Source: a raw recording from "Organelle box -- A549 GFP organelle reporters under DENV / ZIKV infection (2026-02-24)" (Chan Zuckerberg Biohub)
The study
Live A549 human lung adenocarcinoma cells, each well carrying one GFP-tagged organelle marker, were imaged in 3D every 6 hours on a spinning-disk confocal under four conditions: two uninfected wells, one dengue-infected and one Zika-infected. With this marker there are 17 uninfected, 9 dengue and 9 Zika fields.

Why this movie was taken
It is one field of uninfected control well A4, for comparison with infected wells; nobody chose it for what it shows. Left panel: GFP-tagged ATG101, a marker for autophagosome formation sites, as a maximum projection that may not span the cells' whole depth, reduced in size, gamma 0.7, with the brightest parts possibly saturated. Right panel: label-free phase of the same field, one plane. Both are grey; contrast is fixed across the set. Scale 0.352 µm per pixel. There are only 4 frames, at 0, 6, 12 and 18 h after the first; cells can move, divide or detach unseen between them. Bleaching, drift and focus are uncorrected. Fields of one well may overlap and are not independent replicates. Predicted nucleus and membrane channels are not shown.

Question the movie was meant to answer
Without virus, how are the ATG101 signal and the cells' shape, number and arrangement at each time, and does anything change over 18 h?

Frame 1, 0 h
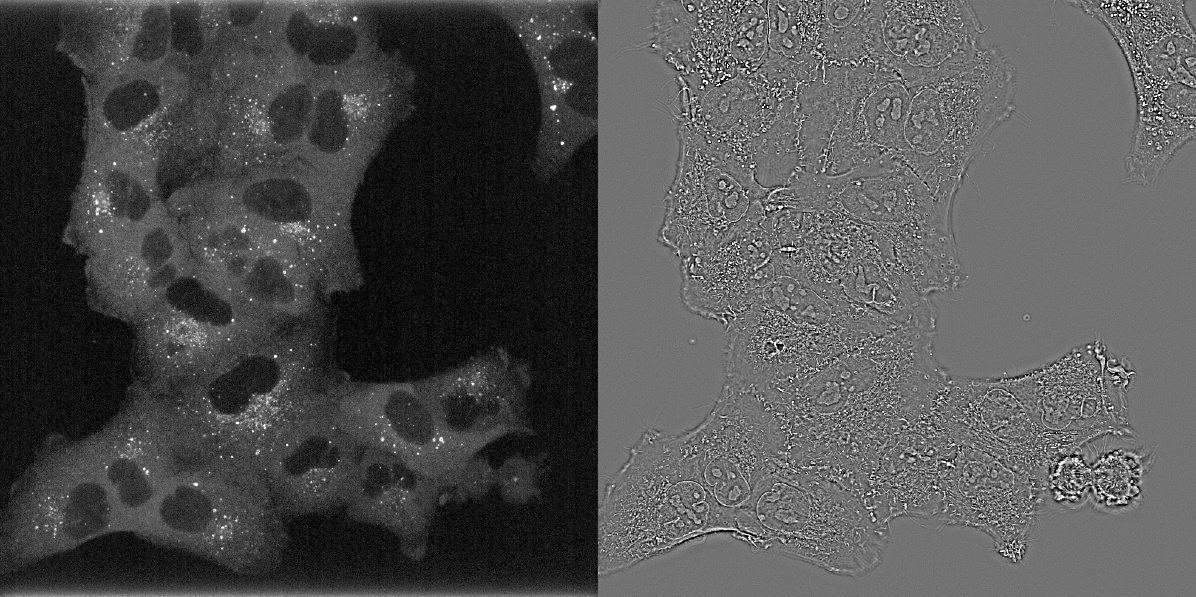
These A549 cells form a spread epithelial island, and each carries GFP-tagged ATG101, a subunit of the ULK1 complex that starts autophagy. In other work, ATG101 stabilises its partner ATG13 (PMC3330011). With ample nutrients mTORC1 restrains the complex, leaving most of it in the cytosol; when that restraint lifts, it gathers on ER-associated sites where phagophores form. This uninfected well sets the baseline, including basal autophagy, against which dengue or Zika effects can be judged.

Here most ATG101 is diffuse in the cytoplasm and largely kept out of nuclei, as expected if much of it sits in large complexes. Nearly every cell also has puncta: fine grains crowded beside the nucleus, plus fewer, brighter scattered dots. Some are probably initiation sites, but the juxtanuclear clusters could also include ATG101 near Golgi or endosomes, or lysosomal autofluorescence, so puncta do not measure autophagic flux.

About twenty nuclei, many with clear nucleoli in phase, lie in flat, joined cells with open substrate around them; a separate, very granular cell enters at the upper corner. One central cell appears to have several small nuclei or vacuoles. Two rounded, blebbing cells of similar size touch the lower margin, pressed together at a narrow waist and held to the substrate by fine fibres. They still hold diffuse ATG101, so they are probably daughters finishing cytokinesis, although blebbing could also mean death.

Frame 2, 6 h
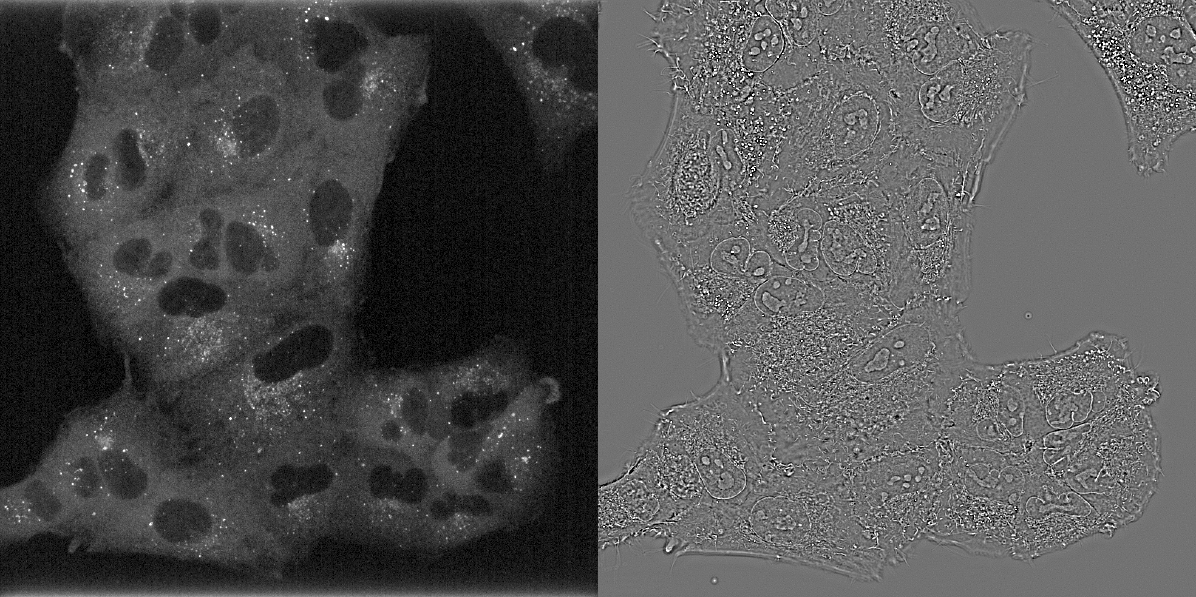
The island keeps spreading, from roughly 60% to nearly 70% of the field, and probably gains cells. The two rounded cells are gone from the lower margin, and flat cells with several additional nuclei, some lobed, now occupy that corner. This fits division better than death: daughters probably reattached and flattened, although cells could have moved in or detached unseen. Neighbouring cells have pushed lamellae into the adjoining gap, while on the opposite side a thin cytoplasmic strand bridges a notch, probably a tether left as the edge moved.

ATG101 remains mainly cytosolic and low in nuclei. Fine juxtanuclear clusters persist beside the two large central nuclei, so this compartment seems stable or continually renewed. Bright puncta have become sparser, from about 13 to 9 per 1,000 µm² of cell, while the diffuse signal falls only about 4% and the dots stay equally sharp. Uniform bleaching or defocus therefore explains this poorly; part is dilution as cells spread, but the total also falls by about a fifth. Fewer initiation sites, or loss of some other punctate pool such as fading autofluorescent lysosomes, could each account for it.

In the centre, phase shows nucleoli and envelopes in the lobed bodies, making nuclei more likely than vacuoles. One nucleus with a small satellite was already present at 0 h, so uninfected cells here have irregular nuclei too.

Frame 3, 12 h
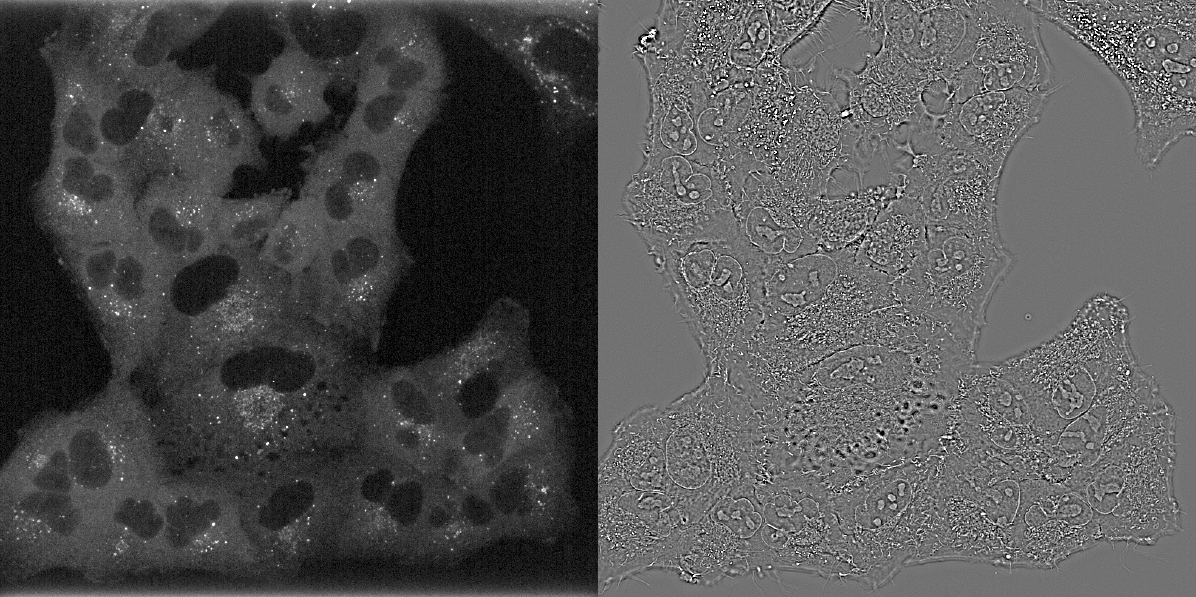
The island gains cells but loses continuity in its upper half, where cells have pulled apart around an irregular gap, in two main parts totalling about 1,000 µm², that was covered by cytoplasm at 6 h. Phase shows fine fibres and thin strands along its edges, so cells retracted while still partly attached. Division probably opened it: the large oval nucleus formerly here is no longer recognisable, and two cells beside the gap carry smaller nuclei that look mottled in phase without prominent nucleoli, as expected soon after mitosis. Rounding before division leaves such fibres, though migration or loss of a cell could add to the gap. Along the lower margin, two similar lobed nuclei lie side by side where one large nucleus lay before, probably another division. The lobe toward open substrate also sends out a broad protrusion.

One large central cell has become vacuolated: many round bodies, the largest about 3 µm across, exclude ATG101 and look dark in phase, unlike its nucleoli. They are probably fluid-filled endosomes, lysosomes or macropinosomes, though lipid droplets remain possible. Vacuolation therefore occurs here without added virus.

This cell keeps its juxtanuclear ATG101 cluster, with no obvious rings around the vacuoles. Clusters persist elsewhere too, but bright puncta across the island stay sparse, at about 8 per 1,000 µm². In other cells an initiation site holds ATG13 for only about three minutes (PMC7138195), so a cluster seen at every time point is not one lasting initiation event and says little about initiation rate.

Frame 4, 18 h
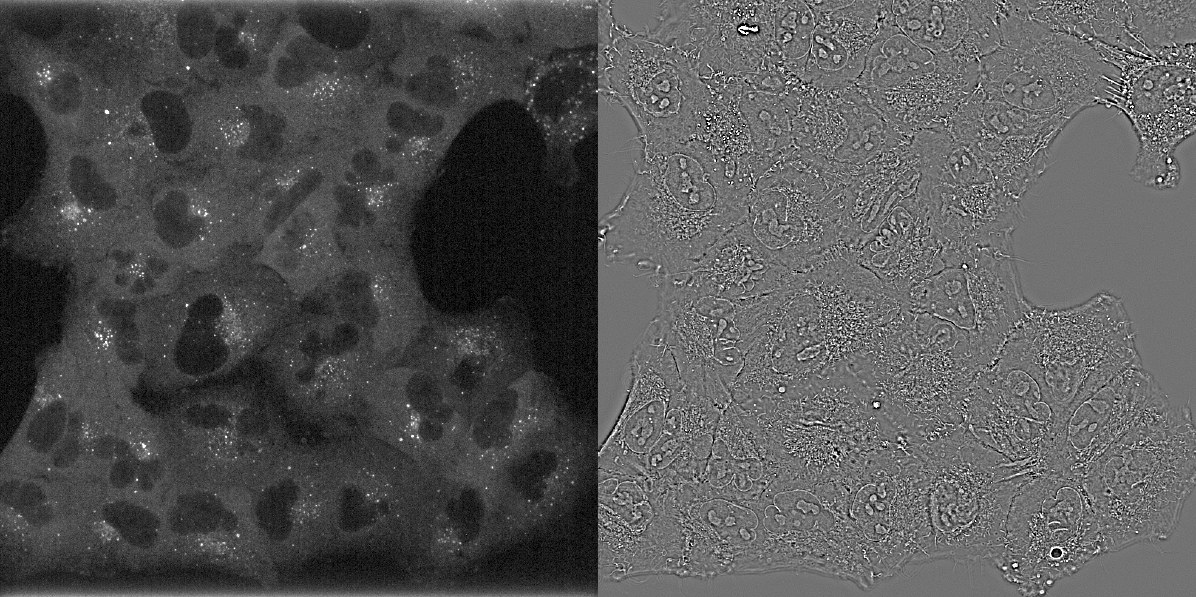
The island becomes continuous again and now covers roughly 85% of the field. Cells have closed the upper gap seen at 12 h, so that opening was temporary; spreading, migration and probably division supplied the cover. At the upper corner, the granular cell has drawn in the broad edge that already reached the island at 12 h, and an island cell has spread into that place. The fine, straight strands between them are therefore more likely retraction fibres than new filopodial contacts.

The vacuolated cell is no longer recognisable. Smaller, lobed nuclei occupy its area, in two groups that each have a fine ATG101 cluster, and between them phase shows thin cytoplasm without the dark vacuoles where ATG101 is unusually weak. Division with vacuole clearance, or loss and replacement by thin or low-expressing neighbours, could explain this. Above it, the other large nucleus, probably the same one shifted, is now constricted but keeps its fine ATG101 cluster.

ATG101 remains mostly cytosolic. Some clusters sit within nuclear notches or amid several nuclear lobes, probably marking the centrosome–Golgi region. Bright puncta stay near 8 per 1,000 µm², against 13 at 0 h, while the diffuse signal is within about 5% of its starting level. The total number of bright puncta changes little while nuclei have multiplied, so each cell now carries roughly half as many. As these uninfected cells crowd, the ATG101 layout persists but its bright puncta have thinned.

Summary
ATG101 belongs to the ULK1 complex, which in other work stays largely cytosolic while mTORC1 is active and gathers at ER-associated sites to start phagophores. These uninfected A549 cells fit that resting state: from 0 to 18 h, ATG101 is mostly diffuse, low in nuclei and concentrated in fine juxtanuclear clusters plus scattered puncta. Some puncta are probably basal initiation sites, but they do not measure flux. Bright puncta nevertheless thin out, mostly in the first 6 h, while the diffuse pool holds steady.

The epithelial island also changes. At 0 h, about twenty nuclei lie in flat, joined cells. By 6 h, two rounded cells have gone from its margin and flat cells occupy that corner, probably after division. At 12 h, upper cells have pulled apart around a gap, probably opened by a dividing cell, and a large central cell is full of vacuoles. By 18 h, cells have closed the gap, the vacuolated cell is unrecognisable, and the corner cell has drawn back, leaving strands to the denser island. Division probably drove much of this growth; the rounded pair at 0 h looks like late cytokinesis, but no mitosis was followed through.

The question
The movie answers partly. All four frames show diffuse ATG101 with juxtanuclear clusters. Bright puncta fall from about 13 to 9 per 1,000 µm² of cell by 6 h and stay near 8. Diffuse signal varies by about 10% and dots keep their sharpness, so uniform bleaching or defocus explains this poorly. Three other uninfected fields, in this and a second well, also decline over 18 h, by about 30 to 45%, so infected wells need time-matched controls.

Cells stay flat and joined, apart from the rounded pair at 0 h and the gap at 12 h. Nuclear bodies rise from about twenty to about thirty-five, and cell cover grows from roughly 60% to 85% of the field. Lobed nuclei make true cell number uncertain. Six-hour gaps hide divisions, deaths and arrivals, and one field cannot represent the well or establish differences from infection.

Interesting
1. Bright ATG101 puncta become sparser as the culture fills. Dense culture lowers autophagosome formation in other cell lines (PMC6063886), so crowding could reduce initiation; recovery from handling, or fading of autofluorescent lysosomes, could also do it. The fall is fairly certain, its cause is not. Vary plating density, image untagged cells, and count ATG13 and WIPI2 puncta.

2. Lobed, notched or clustered nuclei become commoner by 12 and 18 h. Rough nuclear outlines point the same way in three other uninfected fields, so this is probably not peculiar to these cells. Mitotic errors, crowding or imaging stress could cause it; the size of the increase is uncertain. Track H2B-labelled nuclei every few minutes, stain lamin, and compare wells never illuminated.

3. ATG101 clusters often sit in nuclear notches or between lobes, as at 18 h. The centrosome–Golgi region may hold ATG101 there and indent the nucleus. The location is fairly certain; the identity is not. Co-stain pericentrin, GM130, LAMP1 and WIPI2, and depolymerise microtubules.

4. One large cell is vacuolated only at 12 h, without obvious ATG101 rings. This could be transient macropinocytosis or endolysosomal swelling, or stress before loss. The vacuoles are clear, but their nature and fate are not. Use dextran uptake, LAMP1 and lipid dyes, with frequent imaging to follow the cell.

